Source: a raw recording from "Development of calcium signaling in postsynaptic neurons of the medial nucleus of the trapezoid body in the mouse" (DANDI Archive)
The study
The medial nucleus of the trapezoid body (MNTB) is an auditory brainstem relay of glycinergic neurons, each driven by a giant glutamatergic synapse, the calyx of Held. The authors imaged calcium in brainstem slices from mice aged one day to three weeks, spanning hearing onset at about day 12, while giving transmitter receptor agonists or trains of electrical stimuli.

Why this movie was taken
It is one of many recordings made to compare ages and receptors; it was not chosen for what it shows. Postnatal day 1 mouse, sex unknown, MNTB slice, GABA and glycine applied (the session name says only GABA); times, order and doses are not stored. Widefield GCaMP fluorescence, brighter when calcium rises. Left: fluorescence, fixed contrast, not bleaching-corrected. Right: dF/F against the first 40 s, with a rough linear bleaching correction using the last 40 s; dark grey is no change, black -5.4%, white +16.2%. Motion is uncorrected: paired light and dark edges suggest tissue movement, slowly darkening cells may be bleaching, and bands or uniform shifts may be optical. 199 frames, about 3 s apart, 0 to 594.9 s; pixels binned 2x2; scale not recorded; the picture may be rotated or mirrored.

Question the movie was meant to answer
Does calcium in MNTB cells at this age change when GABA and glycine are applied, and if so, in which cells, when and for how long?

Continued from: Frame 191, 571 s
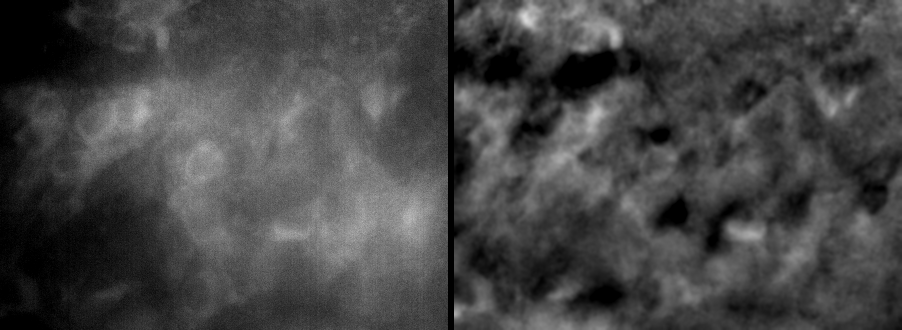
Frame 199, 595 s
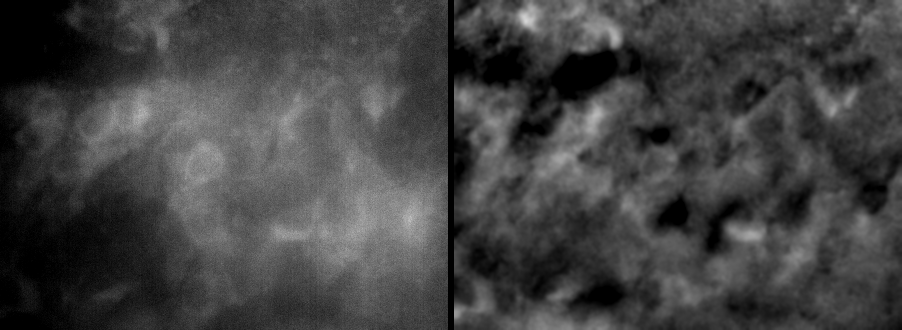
The MNTB neurons end the recording without any soma having shown a calcium rise separable from movement. Between 571 and 595 s the central ring-shaped soma and the angular cell keep their outlines, and the streak and dark patches persist. The faint dimming at 595 s spans cells and the spaces between them, so it is probably optical.

Across the movie, no soma brightened distinctly and recovered, so strong, GABA- or glycine-driven opening of voltage-gated calcium channels is not demonstrated in these cells. The main candidate response is the diffuse rise that began sharply between 153 and 156 s, held from about 205 to 246 s and then declined. It is distinct from the slower lift present since the first frame, and its onset followed no jolt of the slice. Ordinary bleaching, fastest at first, would sag below a straight-line correction rather than rise above it, so a diffuse calcium rise or an optical effect of changing solutions remains. Weak or shunting chloride conductance would explain the lack of somatic responses, but without application times or a responding cell in this field, unhealthy cells or agonist that failed to reach them remain possible.

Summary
At postnatal day 1, GABA and glycine may depolarize MNTB neurons, because newborn neurons generally hold high internal chloride. In immature neurons such depolarization can open voltage-gated calcium channels, which should brighten GCaMP, yet the same conductance can also shunt the membrane [PMC3741556]. Here no soma showed a calcium rise separable from movement, but the field as a whole changed in two phases. Fluorescence climbed from the first frame in somata, neuropil and cell-poor tissue, flattening near 4.7% above reference from about 105 to 153 s. A second, sharper rise began between 153 and 156 s, reached about 8% by 205 s, held until about 246 s and then declined, regaining its 153 s level by about 350 s; that return is partly built in by the bleaching correction. Throughout, the tissue slid slowly, jolted between 117 and 123 s, and jumped in focal depth between 234 and 237 s, so different somata came into view. From 448 s to 595 s the cells showed nothing of their own, with only slow creep and brief field-wide flicker.

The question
The movie answers only in part. A field-wide rise with a clear onset near 153 s, a plateau of about 40 s and a slow decline is the one change timed like a response, but it cannot be assigned to particular cells or proved to be calcium. Its onset came about 30 s after the jolt, during smooth drift, so sudden displacement does not explain it. Two other recordings in the set, one from a one-day-old and one from a three-day-old mouse, turn upward near 150 s, and somata in another recording from this mouse respond from about 135 s; a shared application time is therefore likely, though none is stored. In that same-mouse recording, single somata rose 6-7% over flat surroundings; no tracked soma here departed from its surroundings like that at the onset. Weak or shunting receptor action, unhealthy cells in this field, or responses confined to out-of-focus cells remain possible, and transients shorter than 3 s could be missed.

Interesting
First, the rise from 153 s is also visible in the uncorrected fluorescence, so the correction did not create it. It could be diffuse calcium in neuropil and out-of-focus cells, or an optical or background change as solutions switch; confidence in calcium is low to moderate. Repeating with GABA-A and glycine receptor blockers, a calcium-insensitive fluorophore and confocal imaging would separate these.

Second, the jolts near 120 and 237 s recur at similar times in the recording from the three-day-old mouse, as if something is switched for about two minutes. Perfusion changes are a likely cause; cell swelling during chloride flux is much less so, because the steps take only seconds. Logged valve times and vehicle-only switches would test it.

Third, neurons at this age may differ in their response. In the other recording from this mouse some somata brighten while another darkens, yet here none clearly does either. Differences in chloride load, health or agonist access could explain this; confidence is low. Gramicidin recordings of the chloride reversal potential, a viability dye and brief high potassium would test it.

